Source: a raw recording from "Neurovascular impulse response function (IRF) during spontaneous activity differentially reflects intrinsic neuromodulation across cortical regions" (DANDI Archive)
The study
The authors use widefield imaging of dorsal cortex in awake, head-fixed mice to ask how spontaneous neuronal activity relates to blood changes and to neuromodulator release, while tracking pupil, whisking and body movement.

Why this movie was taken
It is one of many resting-state recordings, not chosen for its content; no stimulus. Female Thy1-jRGECO1a mouse with EEG electrodes, windows over both hemispheres, anterior up (the picture may be rotated or mirrored). Left: neuronal calcium (jRGECO1a). Middle: norepinephrine (GRAB-NE). Right: total haemoglobin (blood volume). Same field in each; brighter is more, darker is less, relative to each pixel's clip median. Black is outside the exposed cortex. Excerpt of 54 s from a 10 Hz recording, 181 frames, about 0.3 s apart; every second middle and right frame is interpolated. Single cells are not resolved. Fluorescence was corrected for haemoglobin absorption, but vessel artefacts can remain; motion and bleaching were not corrected. Scale not recorded. Pupil is 20-29% of eye diameter until about 44 s, then widens to 52%; whisking rises from about 44 s and body movement slightly from then, strongly from about 48 s.

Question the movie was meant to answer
How do calcium, norepinephrine and blood volume vary across cortex and time, and does their relation depend on arousal state?

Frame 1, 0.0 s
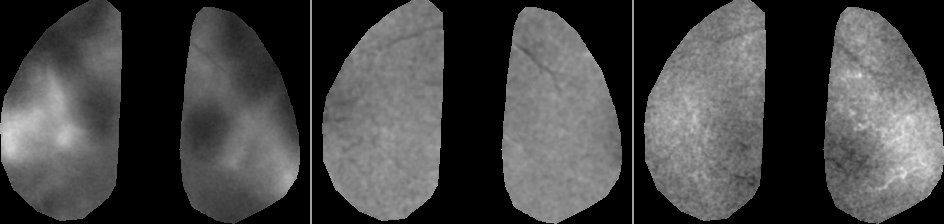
The dorsal cortex is a sheet of local circuits whose activity, chemical state and blood supply are read here together. jRGECO1a reports calcium in Thy1-expressing neurons, mainly excitatory pyramidal cells, so each patch is pooled spiking and dendritic and axonal activity. GRAB-NE reports extracellular norepinephrine, released by widely branching locus coeruleus axons. Total haemoglobin rises when pial and penetrating arterioles dilate. In other work, active neurons and their neighbours relax arteriolar muscle within about a second or two, whereas norepinephrine can constrict vessels and shift neurons toward a desynchronised state. The recording asks whether these relations hold as arousal changes.

The animal is now in low arousal, with a small pupil and no stimulus, yet its cortex is active in patches. Calcium is high across the lateral, mid-posterior cortex of one hemisphere and more weakly in the posterolateral part of the other, while anterolateral and some medial areas are low. Norepinephrine is nearly even and close to its median, suggesting no strong regional release; the thin dark lines are probably residual vessel artefact. Blood volume is raised laterally, most strongly in the hemisphere with weaker calcium, where branching vessels stand out. That mismatch may reflect blood lagging earlier activity, which one frame cannot establish.

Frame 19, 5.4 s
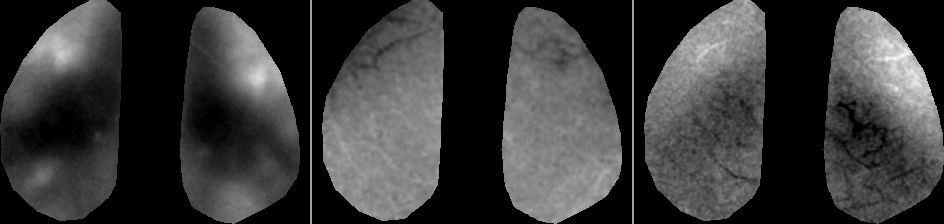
Blood volume is following neuronal activity across the cortex with a lag of about one second, as expected if active circuits relax their arterioles. Posterior and central calcium builds through both hemispheres from 0.6 s to a peak at 1.5 s, collapses at 1.8 s and returns briefly at 2.1 s. Posterior blood volume is highest at 2.4–3.0 s, with branching surface vessels, probably arterioles, swollen with blood. By 4.2–4.5 s those branches have dropped below their median, probably as muscle tone returned and the vessels narrowed.

Activity then moves forward: a broad anterolateral flare at 4.2 s narrows to paired foci, and by 5.4 s blood volume is raised over them while central cortex is low in both signals. The near-mirror symmetry suggests callosal or shared thalamic drive. This supports the earlier guess that blood lags calcium.

Norepinephrine is not flat. GRAB-NE rises about 2% in both hemispheres between 3.0 and 4.2 s as blood falls, then is back by 4.8 s. In a mutant-sensor control mouse from this dataset, broad signal changes by only about 0.1% per µM of blood. Blood falls 1.7 µM here, so absorption of that size explains little. A brief release that helps constrict vessels is likelier, though the two signals change too closely to order.

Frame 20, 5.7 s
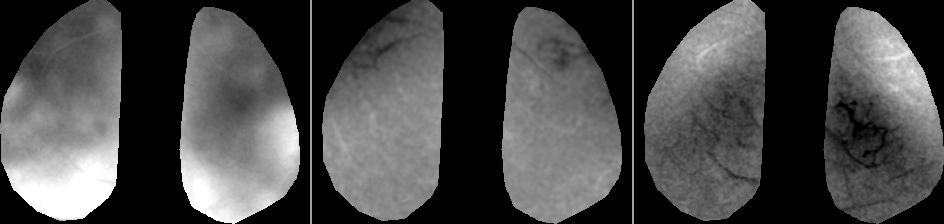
Posterior cortex fires a large, nearly synchronous burst in both hemispheres. Within 0.3 s, jRGECO1a calcium goes from near or below its median to the top of the display range. A lateral area joins strongly in one hemisphere only, central cortex recovers from its trough, and the anterolateral foci fade. In the hemisphere that had a small posterolateral focus at 5.4 s, the burst is strongest nearer the midline, so it did not simply grow outward from that focus. Rapid recruitment after a quiet spell would fit an up-state-like event, in which recurrent and thalamic excitation engage many pyramidal cells together, but the frame interval is too coarse to show where it began.

Posterior blood volume has not responded: it stays below its median and the central vessels remain depleted, while anterolateral blood stays high after its calcium has faded. Both fit the lag noted earlier. Norepinephrine is essentially flat, so no release visibly accompanies the burst, though this norepinephrine frame is interpolated.

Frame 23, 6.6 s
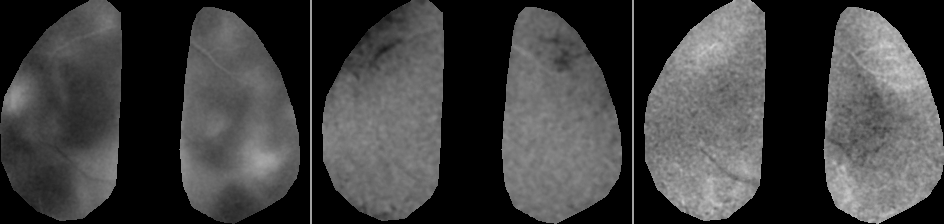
The posterior burst proves brief, and its blood response is now arriving. By 6.0 s posterior calcium has dropped from the top of the range to well below burst level in both hemispheres, so the neurons probably stopped firing together almost at once, perhaps through inhibition or a network down-state. Activity then moves to paired anterolateral foci, which brighten through 6.3 s and fade by 6.6 s, when a lateral patch in one hemisphere and a posterolateral patch in the other are brightest. The bilateral pairing breaks down here, so shared drive does not govern every event.

Blood volume is still low posteriorly at 6.0 s but elevated by 6.6 s, and the depleted central vessels are refilling. This onset 0.3 to 0.9 s after the burst fits arterioles dilating in response to it. Anterior blood is subsiding despite the new foci, whose own response may not have arrived.

GRAB-NE dips about 0.6% as blood rises, and remains lower anteriorly, where blood is high. That is more than the mutant-sensor control predicts from absorption, so a small fall in norepinephrine is possible, but a change this small cannot be assigned with confidence.

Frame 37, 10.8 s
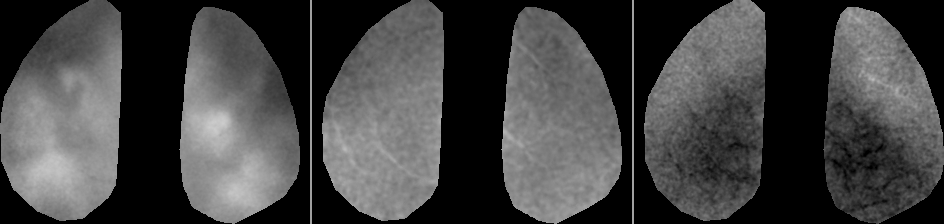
Cortical activity moves around the sheet, and blood volume lags behind. Paired lateral areas fire at 6.9–7.2 s, more strongly in one hemisphere, and quiet by 7.5–8.1 s. Activity then favours anterior areas, with bilateral frontal-central foci at 8.7 s and anterolateral ones at 10.2 s, while posterior neurons are mostly quiet. By 10.8 s the pattern has reversed: posterior and medial calcium is high in both hemispheres and anterior calcium low.

The posterior blood rise at 6.6 s is short-lived. Posterior vessels fall below their median by 7.8 s and, after a partial recovery near 9.6 s, are low again at 10.8 s, when the new burst has not yet brought blood. Anterior blood stays at or above its median meanwhile. The lateral event evokes little blood rise, so coupling is not one-to-one.

GRAB-NE peaks about 2% above its median at 7.8 s in both hemispheres, up from near zero at 6.6 s, as blood falls by 1.3 µM. The swing is far larger than the mutant-sensor control predicts from absorption, so a brief norepinephrine pulse is the likelier reading. It could have constricted vessels and blunted the response to the lateral event. By 10.8 s GRAB-NE is lower although posterior blood is still low, so the two are not locked together.

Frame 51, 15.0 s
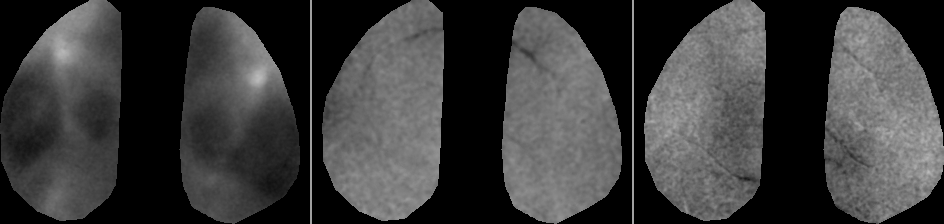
Neurons in lateral cortex now fire repeatedly, and their blood supply follows. As the posterior burst subsides, lateral areas of both hemispheres, probably somatosensory cortex, fire strongly at 11.4 s. They remain active through 12.9 s, with the calcium peak shifting forward along the lateral edge, perhaps as activity passes between connected areas. The pattern fragments at 13.2–13.5 s, but both lateral edges fire strongly again at 13.8 s. Posterior cortex then falls quiet at 14.4 s, and by 15.0 s lateral cortex is also quiet, leaving paired anterolateral foci.

Depleted posterior vessels refill between 11.4 and 12.6 s, consistent with delayed dilation after the posterior burst. Medial-posterior blood falls again by 13.8 s, while lateral blood stays near or above its median. The weak blood response to the earlier lateral event may therefore reflect briefer drive, with repeated firing recruiting more dilation.

GRAB-NE dips by about 1% as blood refills and partly recovers as it falls. At 15.0 s, however, an anterior vessel is dark in both signals, so absorption cannot explain every vessel line. No large norepinephrine release accompanies this sequence; GRAB-NE ends slightly lower than it began.

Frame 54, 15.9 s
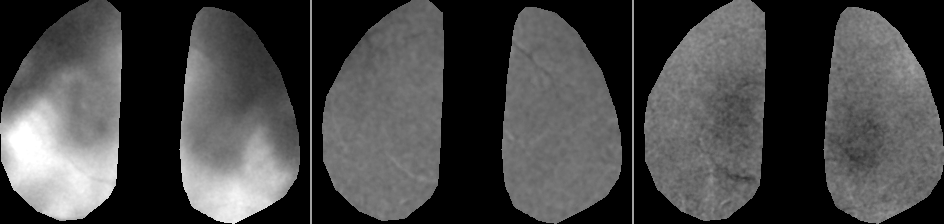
Posterior cortex fires another large bilateral burst after a widespread lull. The paired anterolateral foci spread along the lateral edge at 15.3 s, then fade. By 15.6 s most neurons are quiet, and 0.3 s later jRGECO1a calcium is high across posterior cortex, near the top of its range posterolaterally in one hemisphere. The lull may reflect a network down-state that ends when recurrent or thalamic input recruits many pyramidal cells together. Other large events, such as the anterolateral flare at 4.2 s, had no such deep lull, so silence is not a requirement. A faint posterolateral focus at 15.6 s precedes the burst in the less active hemisphere, but the strongest site has no comparable precursor, so the burst probably did not spread from one visible seed.

Blood has not yet responded: medial-posterior tissue stays depleted and lateral blood subsides after the preceding quiet. In one hemisphere the dark vessel blends into a diffuse deficit, perhaps in smaller vessels. GRAB-NE shows no broad rise; its vessel lines, some bright-dark pairs at 15.6 s, may include slight brain movement as well as residual absorption.

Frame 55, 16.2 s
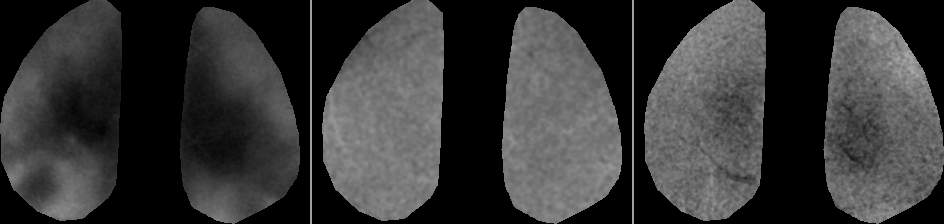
The posterior burst ends abruptly, and the quiet that follows reaches well beyond the neurons that took part. In 0.3 s jRGECO1a calcium falls from saturation to a low level across posterior and lateral cortex in both hemispheres. That is about as fast as the sensor is known to decay, so synchronous firing must have stopped almost at once. Central-medial cortex, which had been at an intermediate level, is now the darkest region on both sides. This favours a shared down-state, perhaps from inhibition or lost thalamic drive, over simple fatigue of the burst's own cells. Weak activity persists posteriorly, broken by a quiet posterolateral patch in one hemisphere.

Blood still shows no response: medial-posterior tissue remains depleted and its dark vessels stand out more sharply, so at 0.3 s dilation is still pending. GRAB-NE rises slightly and evenly. Its even spread would suit diffuse release, but the step is small and follows an interpolated frame, so residual absorption or noise remains possible.

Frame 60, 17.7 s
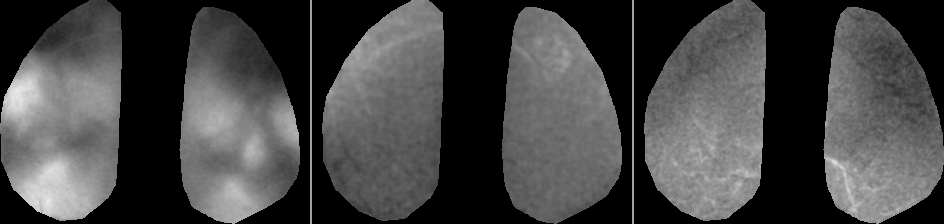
Posterior vessels now deliver the delayed blood response to the 15.9 s burst, while the neurons below have already moved through another cycle. The shared quiet is brief: posterior-medial calcium recovers by 16.5 s, and by 16.8 s posterior and central-medial neurons are active in both hemispheres while anterolateral cortex is silent. Posterior cortex drops out at 17.4 s, leaving central patches mainly in one hemisphere. At 17.7 s that hemisphere fires strongly in lateral and posterior areas, and the other in more scattered patches.

Posterior vessels start to fill around 16.8 s and are fullest at 17.4 s, about 1.5 s after the burst, probably prolonged by the activity that followed. The central deficit clears as anterior blood falls.

GRAB-NE becomes the regional inverse of blood, brighter anteriorly and dimmer posteriorly by about 2.5% at 17.4 s. The mutant-sensor control shows no such regional inverse, so absorption of that size does not account for it. Either extracellular norepinephrine differs between regions or a blood-linked artefact is stronger in this mouse. The small even rise at 16.2 s reversed at once and is not good evidence of release.

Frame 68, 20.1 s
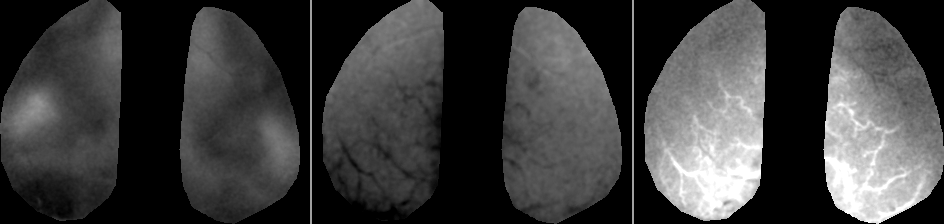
Posterior cortex fires two bursts in quick succession, and its vessels answer with the strongest blood rise so far. After weaker activity at 18.0–18.3 s, jRGECO1a calcium saturates posteriorly at 18.6 s, collapses by 18.9 s, then returns more broadly at 19.2 s, recruiting lateral areas of both hemispheres. Such rapid cycling suggests recurrent or thalamic drive alternating with brief down-states. Paired anterolateral foci follow at 19.8 s; by 20.1 s posterior neurons are quiet and weaker paired lateral foci remain.

Blood volume, which had subsided by 18.0 s, starts rising posteriorly at 19.2 s and floods posterior and central vessel branches by 19.8–20.1 s, 1.5 s after the first burst. The two bursts probably summed, producing more dilation than earlier isolated ones.

GRAB-NE darkens in posterior tissue and a little more along the swollen branches. The extra loss on branches fits residual absorption. The fall between branches is larger than the mutant-sensor control predicts, so part may be falling norepinephrine or an artefact stronger in this mouse. Absorption may also deepen the posterior calcium trough, but 19.8 s calcium stayed higher under similar blood, so most of the drop is probably neuronal.

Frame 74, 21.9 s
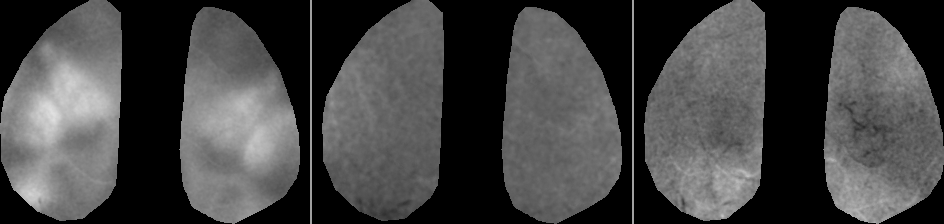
Central and lateral cortex of both hemispheres now fires a burst, so large events are not confined to posterior cortex. Paired anterolateral foci are strong at 21.0 s and persist at 21.3 s. At 21.6 s most neurons are quiet, most deeply in the hemisphere that then responds more strongly. By 21.9 s its central and lateral calcium is high, fitting a shared down-state giving way to recurrent or thalamic recruitment. The 18.6 s burst had no deep lull before it, so silence does not reliably set up a burst.

The large blood response is subsiding. Posterior and central branches stay full to 20.4 s, then empty over about 1.5 s. Central branches in one hemisphere fall below their median by 21.9 s, probably as arterioles regain tone, while posterior blood remains slightly raised. The new burst is too recent to have refilled them.

GRAB-NE reaches its low, about 2% below median, at 20.4 s and recovers steadily as blood drains and its dark branches fade. The recovery exceeds what the mutant-sensor control predicts from absorption, so norepinephrine may be rebounding too, perhaps adding to vessel tone. It begins before the burst and shows no step with it.

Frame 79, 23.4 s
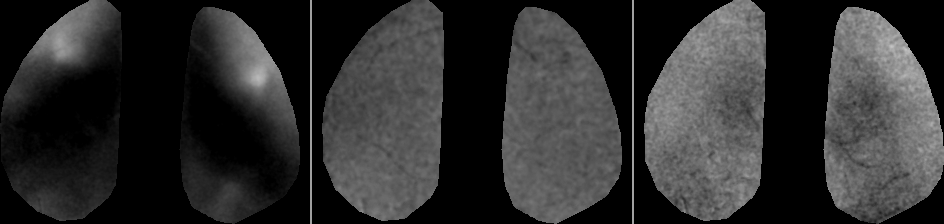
The cortex falls into its deepest shared silence so far, sparing mainly two mirror-image anterolateral foci. The 21.9 s burst breaks up by 22.2–22.5 s, leaving small paired medial-posterior patches. Both lateral edges then fire at 22.8 s, and activity narrows to the anterolateral pair by 23.1 s. In the next 0.3 s jRGECO1a calcium drops to the bottom of the range across central cortex and much of posterior cortex in both hemispheres. This suggests a widespread down-state from lost recurrent or thalamic drive. Absorption cannot explain it, because medial-central blood is low where calcium is darkest.

Central and posterior vessels keep emptying until 22.8 s, probably as arterioles regain tone, then partly refill. By 23.4 s lateral and anterior blood is raised, fitting delayed dilation after the burst and lateral firing. Medial-central tissue stays depleted despite having joined the burst, so coupling is again uneven.

GRAB-NE peaks near 22.2 s and then falls more than 1% by 23.4 s. Part of that fall comes while blood is still draining, up to 22.8 s, so absorption cannot explain it. Norepinephrine is probably declining slightly as the pupil narrows, although some vessel lines still flip with blood.

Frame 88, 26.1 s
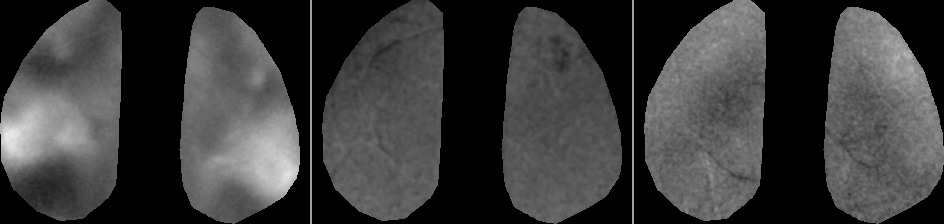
The deep silence begins to lift within 0.6 s, and its effect on blood volume follows. By 24.0 s jRGECO1a calcium has partly recovered across central cortex, with lateral-posterior patches in both hemispheres. Lateral areas then dominate at 24.3–24.6 s while central cortex in one hemisphere falls silent again. The anterolateral pair returns at 24.9–25.2 s, activity weakens by 25.8 s, and at 26.1 s lateral and mid-posterior neurons burst bilaterally, sparing a quiet posterior patch on each side.

Medial-central branches empty to a low at 24.6 s, after the silence, probably as arterioles regain tone once local drive is lost, so lulls as well as bursts may shape blood volume. They refill only partly by 25.8–26.1 s and stay below their median, plausibly a delayed response to the modest recovery at 24.0–24.9 s.

GRAB-NE falls about 1% in both hemispheres between 25.2 and 26.1 s while mean blood rises only about 0.2 µM. The mutant-sensor control would predict almost no change, so a real fall in norepinephrine is likely. Pupil size has slipped to 22% by now, which fits deepening drowsiness.

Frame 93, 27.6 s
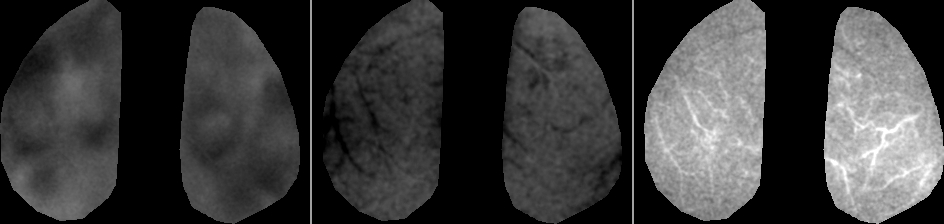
Nearly the whole cortical sheet activates together, and a comparably widespread blood response follows. The 26.1 s burst weakens by 26.4 s. At 26.7 s, jRGECO1a calcium rises across both hemispheres, probably through shared thalamic or long-range cortical drive. Activity then breaks up, with paired central patches and lateral edges at 27.0 s, mainly lateral and anterior-medial areas at 27.3 s, and broad quiet by 27.6 s. Because calcium stayed high at 27.3 s under similar blood, this silence is probably mostly neuronal.

Posterior and lateral branches start filling near 26.7 s and swell through 27.6 s as blood rises almost everywhere, fitting summed dilation from both activations. Medial-central tissue, still slightly depleted at 26.4 s, is well above its median by 27.6 s.

GRAB-NE dims by about 1.2% between 27.0 and 27.6 s as blood rises only 0.4 µM, and its darkest lateral vessels are in the hemisphere with weaker blood branches. Absorption at the strength seen in the mutant-sensor control is far too small for this. Falling norepinephrine is therefore likely, and could itself ease vascular tone and enlarge the blood rise, although the order of the two cannot be resolved.

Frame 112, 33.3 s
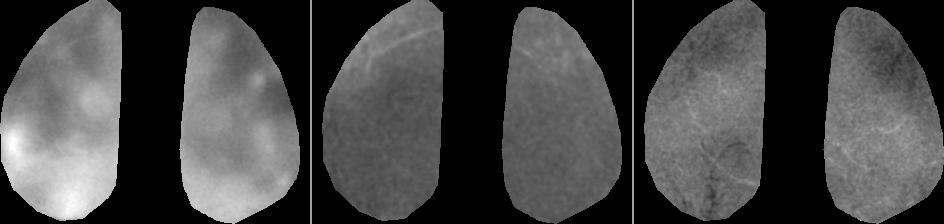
The cortex alternates between regional activity and silence, ending in a strong bilateral posterior burst, and blood volume follows many of these swings. After lateral firing at 28.5 s, jRGECO1a calcium is confined at 29.4 s to paired anterolateral and posterior patches, with a silent central band between them. At 30.0 s posterior neurons of both hemispheres burst. By 30.6 s medial-central blood is depleted while posterior blood is raised. This supports the idea that local lulls let arterioles regain tone, as bursts dilate them. Posterior branches are full by 31.5–31.8 s, plausibly from the posterior firing at 30.0 s and after.

Another deep, shared silence spans lateral and posterior cortex at 31.5 s, followed by paired lateral firing at 31.8 s. Central cortex is active on both sides by 32.4 s, and by 33.3 s posterior neurons and a lateral focus fire strongly, more so in one hemisphere. A posterior vessel there is now depleted; the new burst's dilation is still pending.

GRAB-NE falls to 3.5% below its median at 28.2 s and stays 1–3% below it until about 33 s, while the pupil sits at its smallest, 20–21%. This suggests that norepinephrine has ebbed as the mouse becomes drowsier or falls asleep. Shorter swings still mirror blood.

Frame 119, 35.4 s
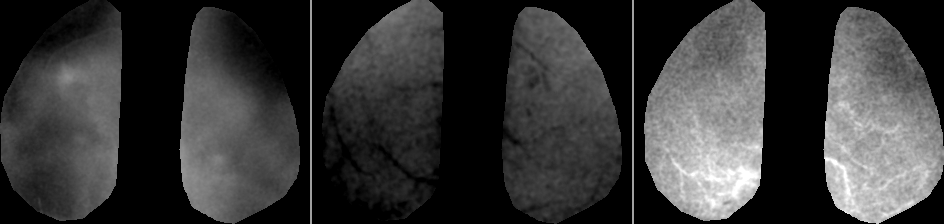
Posterior cortex fires two bursts in quick succession, and its vessels respond with a strong, sustained blood rise. After the 33.3 s burst collapses, jRGECO1a calcium is low in most areas by 33.9 s. It then rebounds at 34.2 s across posterior, central and lateral cortex of both hemispheres, probably through shared thalamic or long-range drive, while anterolateral cortex stays quiet. Activity fragments, and by 35.4 s is weak. Calcium was higher at 34.8–35.1 s under similar blood, so this final decline is probably mostly neuronal.

Posterior branches begin filling by 34.2 s, too soon for the second burst, and are swollen by 34.8 s. They remain full at 35.4 s, fitting summed dilation.

GRAB-NE, briefly back near its median at 33.6 s, falls about 2.7% by 35.4 s and dims almost everywhere. One dark posterior branch matches a blood-filled vessel, so some absorption is present. But the other hemisphere's fullest vessel has no clear dark counterpart, anterior GRAB-NE falls with little blood gain, and the fall is many times what the mutant-sensor control predicts. Falling norepinephrine, which could ease vasoconstriction, is therefore the likelier main cause.

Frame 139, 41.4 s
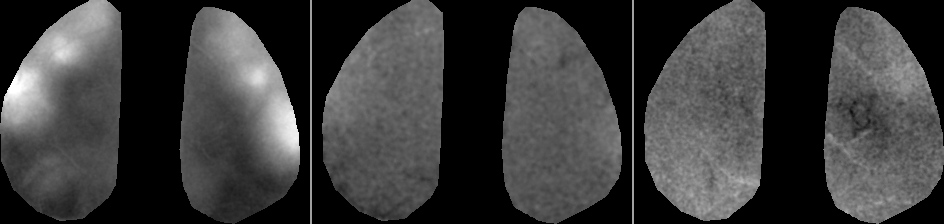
Activity shifts from central cortex, through another shared silence, to the lateral edges, while the large blood response drains. Central neurons and paired anterolateral foci are active at 36.3 s. By 38.4 s jRGECO1a calcium is at the bottom of its range in medial-central cortex of both hemispheres, although posterolateral patches still fire, so this down-state is regional. After a moderate recovery, anterolateral foci flare at 40.5 s over a quiet central band. After a lull at 41.1 s they return at 41.4 s, joined by strong bilateral firing farther back along the lateral edge, probably in sensorimotor cortex.

Posterior vessels empty gradually after 35.4 s, but a central branch in one hemisphere swells at 37.5–37.8 s, plausibly from the central activity at 36.3–36.9 s. Central vessels there are depleted at 41.4 s, fitting regained arteriolar tone after the central quiet. The other hemisphere shows only a weaker deficit.

GRAB-NE stays about 2% below its median and dips again at 38.4 s without a matching blood rise. Between 40.2 and 40.8 s it rises 1.4% in both hemispheres while mean blood does not change, so absorption cannot explain it. Norepinephrine release is probably resuming, with the pupil still near 21% and no movement.

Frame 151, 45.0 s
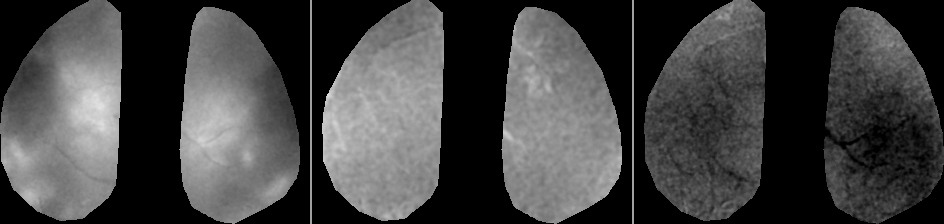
Norepinephrine release is the likeliest explanation for GRAB-NE as the animal begins to arouse. The climb that began near 40.5 s continues: the signal passes its median at about 42.6–43 s, before pupil and whisking increase markedly near 44 s, and is 1.7% above it at 45.0 s. In other work locus coeruleus spiking precedes pupil dilation (PMC7963470), and its branching axons could produce this broad rise. Draining blood adds little by the mutant-sensor control, and GRAB-NE rises at least as much in the hemisphere with the shallower blood deficit.

Lateral firing ends by 42.6 s, leaving a mostly quiet cortex through 44.4 s apart from anterolateral activity. Then, within 0.6 s, jRGECO1a calcium surges in medial-central cortex of both hemispheres, with posterolateral foci. Blood was already low at 44.4 s, so absorption cannot explain this surge.

Central and posterior vessels empty progressively, reaching their darkest at 45.0 s. Lost neuronal drive and norepinephrine-driven constriction may both contribute; their timing overlaps. The 41.4 s lateral burst brings little local blood gain, so constriction may be opposing dilation.

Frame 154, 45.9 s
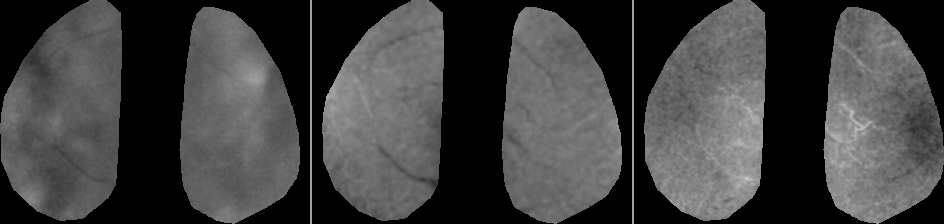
Vessels dilate rapidly across medial-central and posterior cortex, probably answering the calcium surge at 45.0 s. The depleted branches refill between 45.0 and 45.6 s. By 45.6 s a winding central branch, probably an arteriole, is swollen in one hemisphere, and fine medial branches fill in the other. Lateral cortex, where calcium was low during the surge, stays relatively depleted. That match supports local coupling, though the wider rise may include an arousal-related contribution.

The neurons have already quieted: jRGECO1a falls sharply by 45.3 s, posterolateral foci fade by 45.9 s, and a new anterolateral focus appears in one hemisphere only.

GRAB-NE falls by more than 1% as blood returns, remaining brighter laterally in one hemisphere, where blood is lower. The loss is much larger than the mutant-sensor control predicts from absorption, so a brief release that is now subsiding is the likelier reading. The winding branch is slightly darker than its surroundings, a local absorption trace. Relief of norepinephrine-driven constriction could therefore have added to the dilation.

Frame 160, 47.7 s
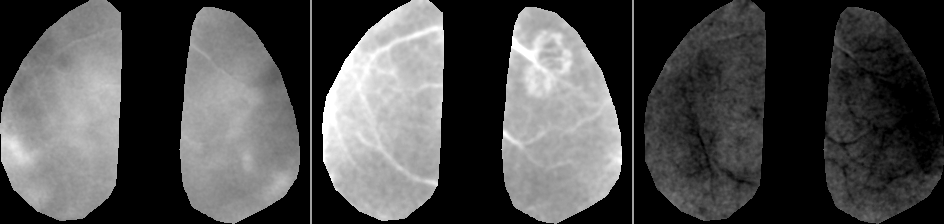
The arousing brain now probably releases norepinephrine across the whole dorsal cortex, and its blood volume collapses. From just after 46.2 s GRAB-NE climbs in both hemispheres to its highest level yet, about 4% above median, after pupil and whisking begin to rise but before strong movement. The brief release that had subsided by 46 s looks like its prelude. Mean blood falls about 1.5 µM over this time, which by the mutant-sensor control would add only a few tenths of a percent. GRAB-NE is also brightest laterally in one hemisphere while blood is lowest laterally in the other. The anterior loops in GRAB-NE have no blood counterpart and remain unexplained.

Blood peaks medially near 46.2 s, then falls, earliest and deepest laterally. The winding central branch turns from swollen to depleted by 47.4 s. This global loss fits norepinephrine-driven constriction, though both signals change too closely to establish order.

Neurons are not silent: calcium stays moderate, then jumps bilaterally at 47.7 s, most in medial-central cortex, with posterolateral foci. Blood was already nearly as low at 47.4 s, so this is probably mostly neuronal. Calcium and blood now diverge.

